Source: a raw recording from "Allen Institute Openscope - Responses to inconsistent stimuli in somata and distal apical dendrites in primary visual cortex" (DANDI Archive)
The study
Mice were habituated to head-fixation on a running disc and to repeating, consistent visual sequences. Inconsistent events were then introduced over several sessions of two-photon imaging of cell bodies or distal apical dendrites of layer 2/3 or layer 5 pyramidal neurons, to ask how each responds and whether responses change with experience.

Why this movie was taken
It is one of 50 sessions from 13 mice, not chosen for what it shows; session 4 of 4 deposited for this animal. Awake male mouse 433458 (Rbp4-Cre_KL100;Camk2a-tTA;Ai93, 113 days old); layer 5 pyramidal cell bodies in primary visual cortex, 375 µm deep. One panel: GCaMP6f fluorescence, brighter when calcium rises with activity. Squares flow leftward (temporal to nasal) at 50 degrees/s throughout; from 17.1 to 21.1 s, 25% reverse direction. The mouse runs throughout (2 s means 8 to 16 cm/s); pupil diameter is 0.54 to 0.61 mm. The clip is 160 frames over 47.58 s, about 0.3 s apart, each averaging 9 raw frames, so faster changes are blurred. Single plane, 0.781 µm per pixel (field about 386 by 389 µm), motion-corrected by the authors, lightly smoothed, fixed contrast, no bleaching correction; orientation may be rotated or mirrored.

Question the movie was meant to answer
Does fluorescence of layer 5 cell bodies change during the clip, in which cells and when, and is any change related to the inconsistent flow?

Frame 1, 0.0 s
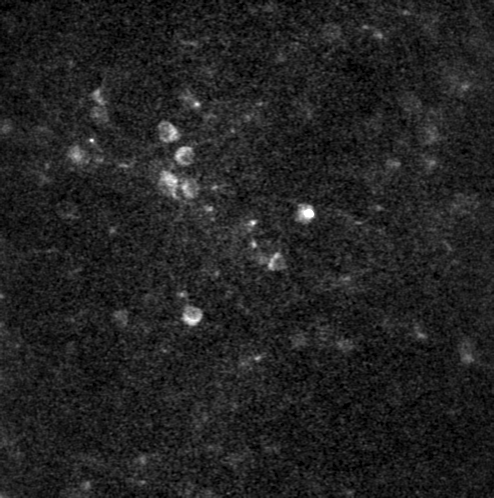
Layer 5 pyramidal neurons are the main output cells of primary visual cortex. Their basal dendrites collect local and feedforward visual input, while an apical dendrite climbs to layer 1, where feedback about context and movement arrives. When these cells spike, calcium enters through voltage-gated channels and GCaMP6f brightens, rising within tens of milliseconds and fading over several hundred, so each frame sums recent spiking rather than single spikes.

The mouse is running, which in other work raises visual cortical gain, and every square is still flowing in one direction. From 17.1 s a quarter of them will reverse. A response then could signal a violated expectation, but could also come from cells tuned to the opposite direction.

For now, only a sparse set of cells stands out. Several, including a loose cluster of about five, show a lit cytoplasmic rim around a darker nucleus, as expected of a largely nucleus-excluded indicator in healthy cells. Others are barely above background. Small bright spots between somata are probably processes, some of them apical dendrites cut in cross-section. One soma carries an intense spot on one side, perhaps a dendrite or an indicator accumulation. A single frame cannot separate activity from expression level or focus; only change over time can.

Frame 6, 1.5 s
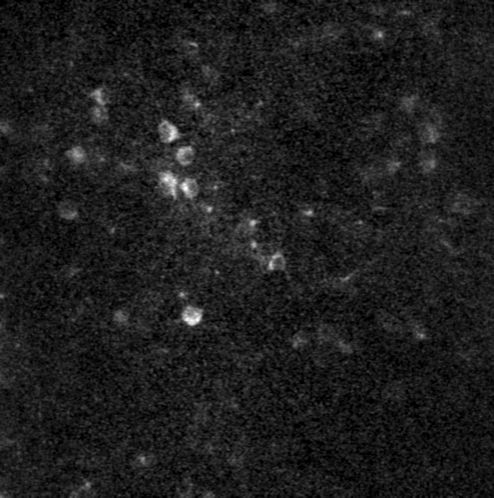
Individual layer 5 cells are spiking and falling silent at different times, although the flow is constant. The soma with the intense spot fades over 1.5 s, with a slight rebound at 0.9 s, until only a small remnant marks its place. This looks like the tail of a calcium transient that began before the clip, perhaps prolonged by a few late spikes. That weakens the earlier idea of a fixed indicator accumulation: most of this signal was calcium.

As that cell declines, others rise. The isolated bright soma below the cluster peaks around 0.6 s, when a thin process, probably a dendrite, lights up above it. A faint cell on the far side of the field flares at 0.9 s and then dims, while another, beside the cluster, brightens by 1.2 s. The cluster itself is steadier.

Such staggered, cell-specific changes argue against a shared brightness or focus shift. They are the baseline variability that any response to the reversal must exceed.

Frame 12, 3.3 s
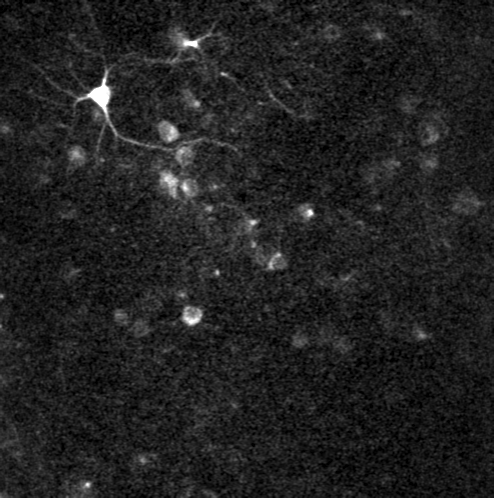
One layer 5 neuron has just fired a strong, probably high-frequency burst. The upper soma of a stacked pair stays dim through 2.7 s, is intensely bright at 3.0 s and brighter still at 3.3 s, while its immediate neighbours and the cluster barely change. Calcium has also risen in its basal dendrites, revealing a radiating arbor with one branch extending over 100 µm. In other work, action potentials back-propagate into such branches and open voltage-gated calcium channels there. That is the likely cause here, though local dendritic spikes could contribute.

A second cell, toward the near edge of the field, starts faintly at 3.0 s and lights up with its own processes by 3.3 s. A third, beyond the cluster, flares only at 3.3 s. These close onsets may reflect shared input or chance. Thin stretches of dendrite farther off also light up, but their parent cells are uncertain. None of this can be a response to the reversal, still almost 14 s away.

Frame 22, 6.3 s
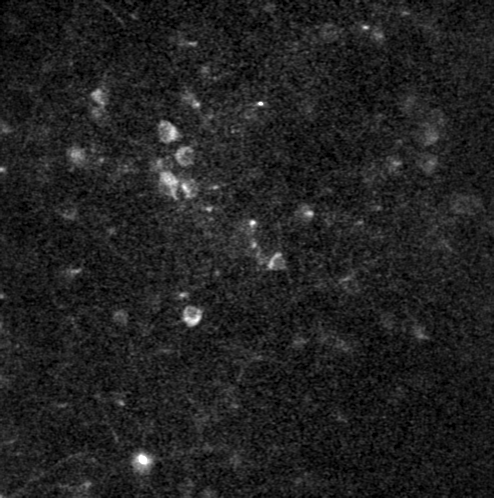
The neuron that burst is clearing its calcium, and its dendrites recover before its soma. By 3.9 s the long arbor has vanished except for short stumps, while the soma stays bright and fades gradually to near its dim partner's level by 6.3 s. Thin branches have more membrane per volume, so pumps and exchangers can empty them faster; their weaker signal also sinks into the background sooner. The smooth decline suggests the burst ended without a strong repeat, though a few trailing spikes could have slowed it. The second cell near the edge also collapses by 3.9 s.

Activity passes to other neurons. A cell beyond the cluster's flank emerges by 4.2 s, shows a clear cytoplasmic ring at 5.4 and 5.7 s, then fades by 6.3 s. Only then does a soma at the opposite edge, dim until 5.7 s, fire strongly. The cluster and isolated ringed soma stay steady, from sustained firing or high resting indicator signal. Constant flow thus still accompanies sparse, unsynchronised events.

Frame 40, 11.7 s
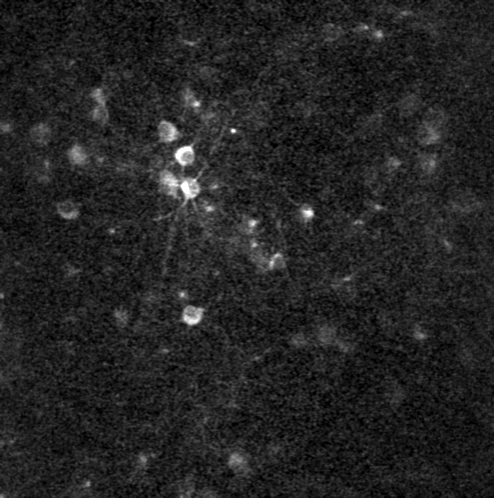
Two neighbouring layer 5 neurons in the cluster have just fired strongly, probably in bursts. Both are ordinary dim rings through 11.4 s, yet by 11.7 s their somata are intensely bright, so they start within the same 0.3 s frame. Calcium also fills basal dendrites radiating from the lower one, with a branch running some 60 µm, as in the burst at 3 s. The two cluster cells beside them barely change, so this is not a focus or brightness shift. Shared input or a direct synaptic connection could explain the pairing, but so could chance, and their firing order is unresolved.

Their large rise means their earlier steady glow was not near-saturating; resting indicator signal now looks more likely than strong sustained firing.

Before this, the soma that fired at 6.3 s flares again at 7.8 s and fades, an edge cell starts at 7.5 s and peaks at 8.4 s, and dendrites without a clear parent soma light up at 9.0 s. The soma with the one-sided spot fires at 9.6 s and again at 10.8 s. At 11.1 s a dim cell near the field edge lights up with long processes. All this precedes the reversal by over 5 s.

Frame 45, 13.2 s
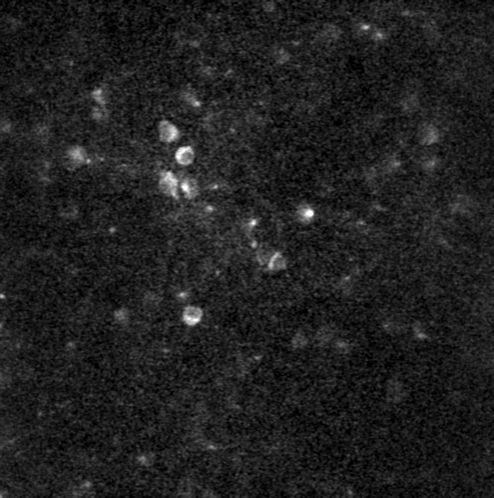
The paired cluster neurons are now firing independently, which weakens the case for one shared input driving both. The lower cell keeps its calcium high through 12.0 s, then declines without a clear second rise, and its basal dendrites again recover first, nearly gone by 12.3 s. As it peaks, the cluster neuron at its lower-left side also brightens, at rest at 11.7 s and clearly up at 12.0 s, so local activity spreads by one cell within a frame. The upper cell has already dimmed by 12.0 s, but flares again at 12.6 s, most likely from a second burst, while its former partner keeps fading. A thin beaded branch running past the pair is lit only briefly around 12.0 s; its parent is uncertain.

The soma with a one-sided bright spot, away from the cluster, also dips at 12.0 s and rises to a peak at 12.6 s. This timing could reflect common drive or chance; the steady isolated ringed soma argues against a focus shift. A cell across the field shows a brief ring at 12.6 s and is faint by 12.9 s. Repeated firing under constant flow, still about 4 s before the reversal, means single flares afterwards will prove little.

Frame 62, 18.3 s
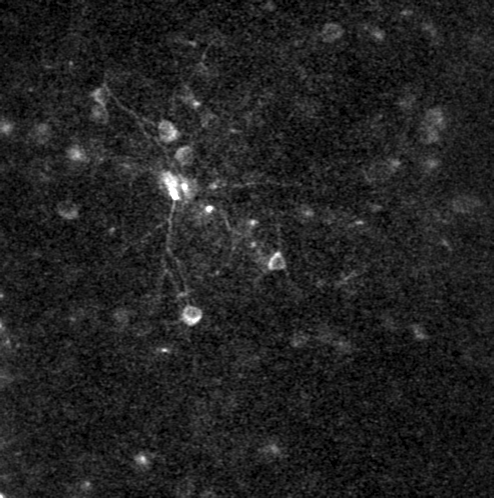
A neuron in the lower part of the cluster has fired strongly, just after a quarter of the squares reversed at 17.1 s. Its soma is still ordinary at 17.4 s, begins to brighten at 17.7 s, and by 18.3 s is intense while calcium fills long branches, one running about 75 µm away from the cluster. The triangular soma nearby also brightens, with short dendrites of its own. Elsewhere the soma far below that fired at 6.3 s flares at 17.7 s, and a dim cell near the field edge strengthens. The rest of the cluster and the isolated ringed soma do not join in.

This is therefore a sparse event, not a population-wide one. The reversal could have driven it, through opposite-direction tuning or a mismatch signal, but chance remains plausible. A soma at or overlapping this position had already brightened at 12.0 s under uniform flow, and just before the reversal a side cell flared at 14.1 s, while the spotted soma and the edge cell, with long processes, fired from about 15.9 to 16.5 s. Meanwhile, the middle cluster neuron, upper of the earlier pair, was back near rest by 13.8 s and then fired two further bursts, at 14.1 and 15.3 s.

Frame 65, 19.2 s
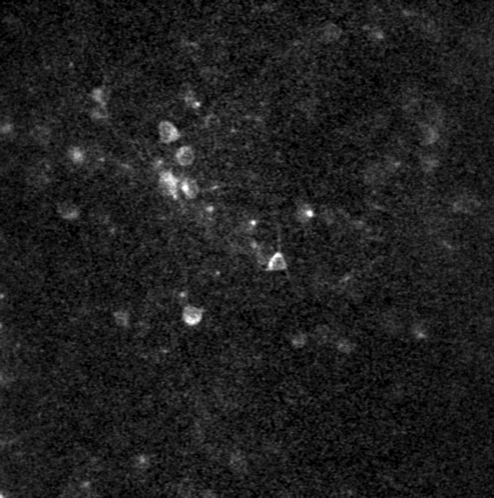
The lower cluster neuron is clearing its calcium while the reversed flow continues, so if the reversal drove its burst, the drive was brief or quickly adapted. Its long branches are essentially gone by 18.6 s, when its soma is still bright; the soma then falls close to its resting level by 18.9 to 19.2 s, repeating the dendrites-first recovery of earlier bursts.

The triangular neuron follows separately. It peaks at 18.6 s, as the cluster cell fades, with calcium filling an upward process and diverging basal dendrites. Its soma then dims by 18.9 s and holds a moderate level, probably slow clearance with a few further spikes. A ringed cell to one side of the cluster flares only at 18.9 s, and a soma with a one-sided bright spot, probably the one active at 16.5 s, rises at 19.2 s.

These staggered peaks, with the isolated ringed soma nearly steady, resemble the baseline succession more than a shared, time-locked mismatch response. Delayed or cell-specific responses remain possible.

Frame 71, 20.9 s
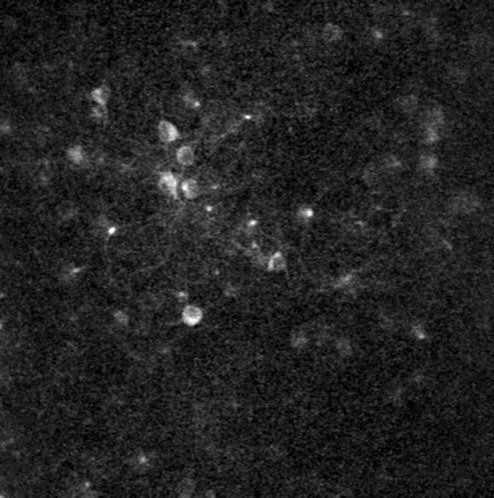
Layer 5 firing keeps passing from cell to cell in the reversal's last two seconds, with no sign of the population building up together. The ringed cell beside the cluster stays lit through 19.8 s, then fades. The soma with the one-sided spot is strongest from about 19.8 to 20.6 s and dimmer by 20.9 s, so it probably fired repeatedly rather than once. A soma near the far edge flares at 20.0 s, and the upper cell of a stacked pair, probably the one that burst at 3 s, peaks briefly at 20.3 s. The triangular neuron loses more of its calcium, while the cluster somata and isolated ringed soma change little.

At 20.9 s, two compact spots with thin attached branches light up on opposite sides of the cluster, without a matching somatic flare. They are probably dendrites of neurons above or below this plane; whether they share a parent is unclear. Flow returns to normal only at 21.1 s, so its restoration cannot explain them.

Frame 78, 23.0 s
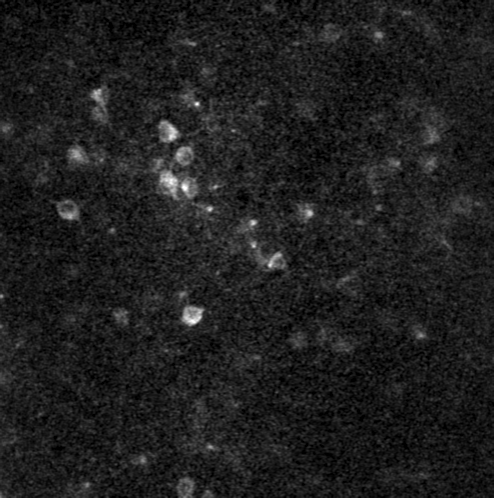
Restoring uniform flow at 21.1 s does not visibly recruit the layer 5 population: the cluster somata, triangular neuron and isolated ringed soma stay nearly steady. A ringed cell to one side of the cluster, possibly the one active around 19 s, brightens at 21.2 s, fades to near background by 22.1 s, then flares more strongly at 23.0 s. The first rise falls close enough to the restoration to be a response, but the second comes almost 2 s later, so intermittent firing is an equally good explanation. The soma with the one-sided spot also flares again at 21.8 s and is still bright at 22.1 s.

The two dendrites lit at 20.9 s part ways: one is dark by 21.2 s, while the other fades only by 21.5 s. That weakens the case for a shared parent, although branches can clear calcium at different rates. Another short process peaks at 21.2 s, and one beyond the isolated ringed soma appears by 21.8 s, is brightest at 22.1 s and decays by 22.7 s. Both probably belong to neurons outside this plane.

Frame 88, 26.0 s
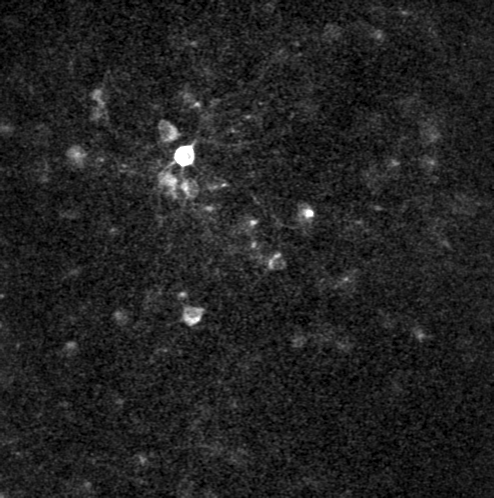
A ringed neuron in the middle of the cluster has just fired strongly, almost 5 s after uniform flow returned. It is an ordinary dim ring through 25.7 s, but by 26.0 s its soma is intense and calcium fills several dendrite bases. Its cluster neighbours stay near their earlier levels. This is the upper cell of the 11.7 s pair, the one that fired on alone at 12.6 s, and it again bursts without its former partner. A thin branch between the cluster and the spotted soma also lights up, but its parent is uncertain.

The spotted soma is active in the same frame: it is bright from 23.9 to 24.5 s, falls by 25.4 s, then rises again at 26.0 s, continuing its intermittent activity across all flow conditions. The ringed side cell, bright at 23.0 s, has nearly faded by 24.5 s. At 25.1 s several processes light up far below the isolated ringed soma without a clear parent soma, and are dark by 26.0 s.

This burst is in a different neuron from the one that fired at 18.3 s, so it does not test that cell's response. It does show that a strong burst in this cluster needs no reversal.

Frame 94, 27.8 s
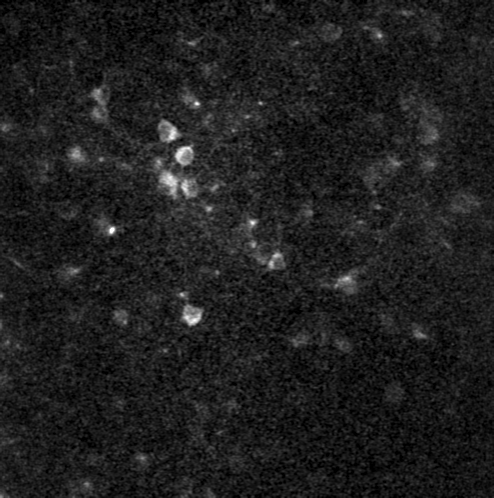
The middle cluster neuron probably fires a second burst before recovering: its soma and dendrites dim slightly at 26.3 s, strengthen again at 26.6 s, then the dendrites disappear first and the soma returns to a bright ring by 27.8 s. Its neighbours stay near baseline.

At 26.3 s a compact spot to one side of the cluster lights up with two long branches, one running about 65 µm toward the cluster. The branches mostly fade by 26.9 s and the spot dims by 27.2 s, then the spot flares again at 27.5 s. This is probably an apical trunk crossing the plane and giving off oblique dendrites, its soma lying deeper. A soma near the far edge flares in the same frame as the spot's first rise, 26.3 s, and fades by 27.2 s, so shared input is possible, but so is chance.

The spotted soma falls nearly silent, a beaded dendrite lights briefly at 27.5 s, and a soma beyond the triangular neuron rises with its processes from 27.5 s. Repeated, sparse firing thus continues long after uniform flow returned.

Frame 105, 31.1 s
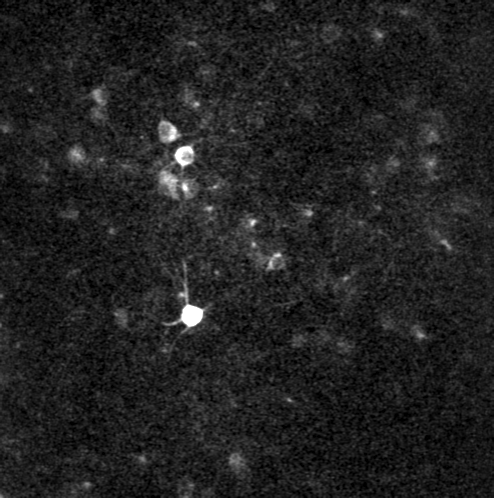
The isolated ringed neuron, near rest since a small rise at 0.6 s and little changed by the reversal or the return to uniform flow, has just fired what is probably a strong burst. It is an ordinary ring through 30.5 s, starts to brighten at 30.8 s, and by 31.1 s calcium fills its soma and several processes, one running about 30 µm toward the cluster. Lying in the plane of the soma, these are probably basal dendrites invaded by back-propagating spikes. Its earlier glow was therefore mostly resting indicator signal, and its quiet during the reversal was not an inability to respond.

The middle cluster neuron flares at 31.1 s, after fading to baseline by 28.4 s, and the uppermost cluster neuron begins to brighten in that frame; the two lower cluster cells stay steady. Shared input is possible, but one coincidence is weak evidence.

Earlier, a soma with a one-sided spot flares at 29.0 s and decays through 30.5 s. At 29.6 s a compact spot near the edge and long dendrites light up, probably one out-of-plane neuron's arbor, and they vanish by 30.5 s except for the spot. These events come 8 to 10 s after normal flow returned.

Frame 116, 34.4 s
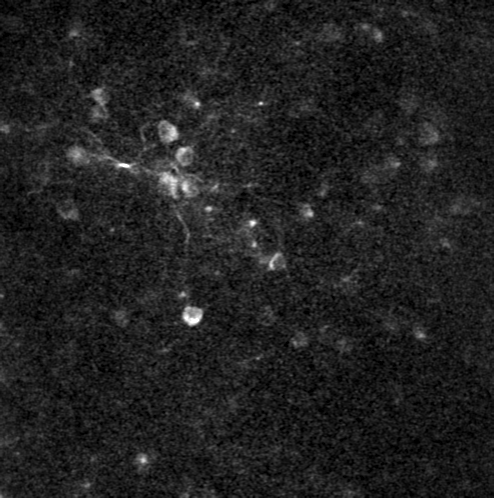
Three nearby layer 5 neurons have now fired within about half a second. The uppermost cluster neuron, quiet until 30.8 s, reaches an intense peak at 31.4 s with calcium in its proximal dendrites, one frame after the middle cluster neuron and two after the isolated ringed neuron began. This is the closest group of strong bursts so far, 10 s after uniform flow returned. Brief shared drive is plausible, but the two lower cluster cells stay at rest, so any such drive is selective.

All three then clear. The isolated ringed neuron's processes are nearly gone by 31.7 s, while its soma returns to a ring by 32.3 s and is still brighter than before the burst. The middle cluster neuron dims, then flares again at 32.6 s, in the same frame as the spotted soma and the soma far below that fired at 6.3 s. The spotted soma had also flared at 31.4 to 31.7 s while the cluster neuron was fading, which favours chance or only intermittent shared drive.

At 34.4 s a dendritic arbor running past the cluster fills with calcium, though no nearby soma fires comparably. A compact, intense segment beside the cluster lights up along with thin branches spanning more than 100 µm. Most of it probably belongs to one neuron whose soma lies outside this plane, but overlapping arbors cannot be excluded.

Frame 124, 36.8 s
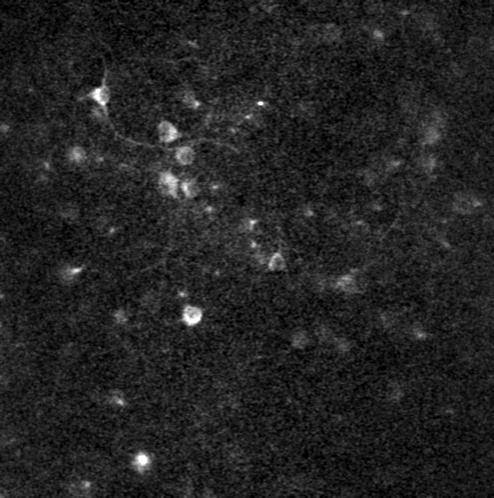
The upper neuron of the stacked pair has just fired a strong burst, probably its second large one, since the cell in this position burst at 3 s. It is still dim at 36.5 s, yet at 36.8 s its soma is intense and calcium fills an upward process and a branch curving past the cluster for roughly 100 µm. Its partner and the cluster stay steady. Similar long-branch invasion in both bursts, more than 30 s apart, fits reliable back-propagation.

Earlier, the arbor beside the cluster stays lit at 34.7 s and mostly clears by 35.3 s, leaving a weak segment. The spotted soma flares briefly at 34.7 s. Far below, the cell that fired at 6.3 and 32.6 s brightens again by 35.3 s and peaks at 35.6 s with long radiating branches, which vanish while its core stays bright. At 35.9 s the isolated ringed soma brightens a second time, more weakly than at 31 s and with no clear dendritic filling, and a ringed cell across the field flares. This succession, about 14 to 16 s after normal flow returned, again looks like ongoing activity.

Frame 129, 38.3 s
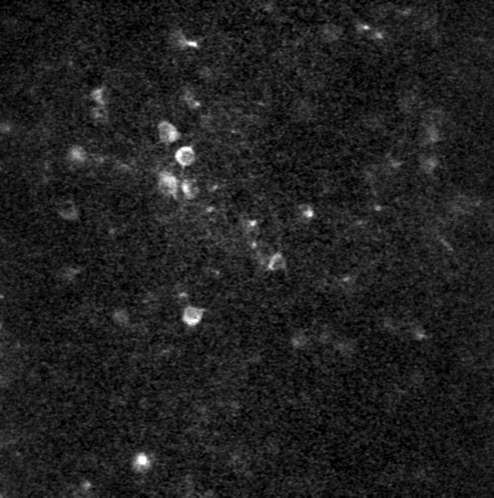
The middle cluster neuron has fired again, more weakly than at 26.0 s. It is an ordinary dim ring through 38.0 s, then its cytoplasm brightens sharply at 38.3 s around a still darker nucleus, with only a short process visible. This suggests fewer spikes, or a burst caught early. Its cluster neighbours hold steady.

The upper stacked neuron loses most of its long-branch signal by 37.1 s and its soma is close to rest by 37.4 s. This peak was only about half as high as the one at 3 s, so a faster return is partly expected. Even from the same brightness, however, the soma took about 1.6 s to fall that far after 3 s and 0.6 s now. The earlier burst was therefore probably followed by trailing spikes, or its larger calcium load was slower to clear.

Near the field edge above the cluster, a compact structure beside a faint soma-like glow fires at 37.7 s. Thin branches up to about 90 µm away light up with it and persist at 38.0 s, then vanish before the core, so they probably share a parent. A spotted soma flares at 38.0 s, while the bright cell far below brightens again at 37.7 s, so it is still spiking. Uniform flow still accompanies staggered activity.

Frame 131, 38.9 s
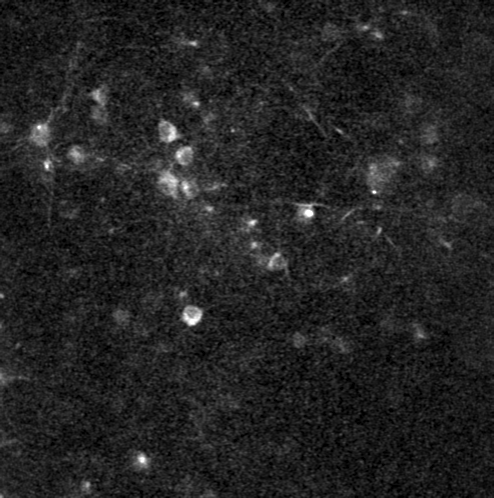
Two layer 5 neurons on opposite sides of the field start firing almost together, while the cluster does not start with them. Near one edge, the soma that fired with long processes at 11.1 and 16.2 s is barely above background at 38.3 s, appears faintly at 38.6 s and is clear by 38.9 s. Calcium again fills processes extending roughly 70 to 80 µm in two directions, probably dendrites invaded by back-propagating spikes. Across the field, a broad, diffuse glow follows the same course, probably a soma just out of focus. Several thin branch segments light up around it, but not all need be its own.

The spotted soma also strengthens by 38.6 s and stays bright, with a thin process crossing beside it at 38.9 s. Shared input or a brief change in state could explain the near-coincidence, as could chance, but it comes almost 18 s after the reversal ended.

The middle cluster neuron brightens a little further to a peak at 38.6 s, then dims by 38.9 s without its long dendrites filling, which favours a few spikes over a strong burst.

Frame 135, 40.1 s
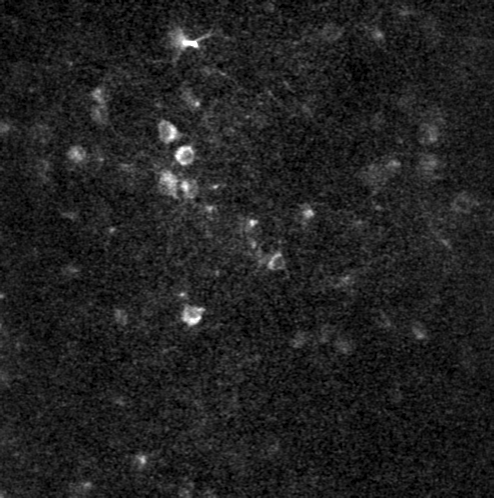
A neuron near the field edge above the cluster is firing strongly again, about 2 s after its 37.7 s event. Its compact segment is nearly quiet through 39.5 s, then turns intense at 39.8 s with short branches, and stays so at 40.1 s. The soma-like glow beside it brightens in step, so the glow is probably the parent soma, slightly out of focus, and the segment a thick proximal dendrite crossing the plane.

Meanwhile, the two cells that started together at 38.6 s clear together. The edge cell's long processes are nearly gone by 39.2 s and its soma is close to background by 39.8 s, while the diffuse soma opposite fades over the same period. This brief overlap still allows shared input or chance. The spotted soma also declines after 39.2 s.

The middle cluster neuron brightens modestly at 39.2 s and again at 40.1 s, probably from a few spikes, without visible dendritic filling. The uppermost cluster neuron shows a similar small rise at 39.2 s, as it had fired with the middle one at 31 s; the two lower cluster cells stay steady.

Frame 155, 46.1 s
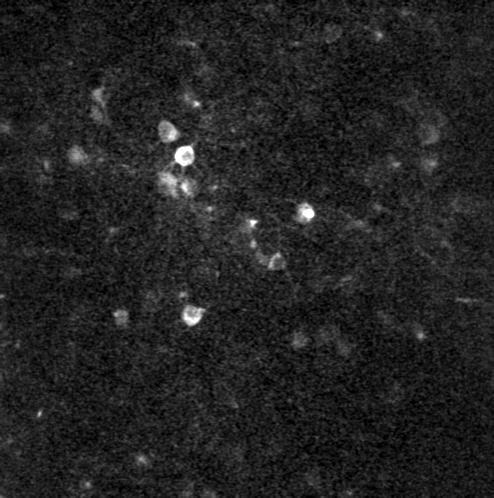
A dim layer 5 neuron beside the isolated ringed one fires a strong burst, its only clear event so far. It is barely visible through 42.2 s, rises at 42.5 s and peaks at 42.8 s, when its soma is intense and thin dendrites have filled with calcium for roughly 45 µm. The dendrites are gone by 44.0 s, while the soma is still fading at 46.1 s, the same recovery order as before. Its ringed neighbour stays steady.

The middle cluster neuron fires intermittently: dim at 41.0 s, bright at 41.9 to 42.2 s, then a quiet ring until a stronger event at 46.1 s. The spotted soma flares in that same frame, as at 12.6, 26.0 and 32.6 s. Repeated pairing makes some shared drive more plausible, although each has also fired alone.

Meanwhile the neuron above the cluster clears by about 41.0 s, and a spot between the cluster and the triangular neuron flares at 41.9 s with a soma-like glow and decays over several seconds. At 44.3 s a dim soma across the field from the burst cell flares and fades within about 1.5 s. Some 25 s after the reversal ended, activity remains sparse and staggered.

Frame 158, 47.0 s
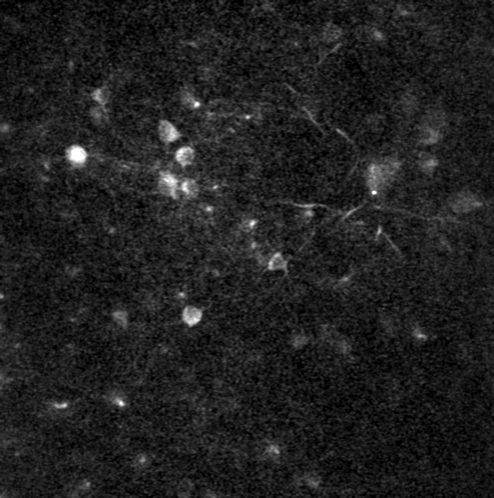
A neuron with its soma probably just out of focus is firing strongly as the clip nears its end. Its diffuse glow is faint at 46.7 s and clear at 47.0 s, when thin branches up to about 100 µm away light up around it. Most are probably its basal dendrites carrying back-propagated spikes, though some may belong to other cells. It may be the diffuse soma active at 38.6 s.

The side cell beyond the cluster also starts at 46.7 s and is intense by 47.0 s, with faint processes toward the cluster. Meanwhile the middle cluster neuron peaks at 46.4 s and returns to a ring by 47.0 s, while the spotted soma is already fading at 46.4 s. They overlap without moving in step, so shared drive remains only possible.

Strong events before, during and 26 s after the reversal show that this single trial gives no clear evidence of a population response to inconsistent flow; cell-specific responses would need repeats.

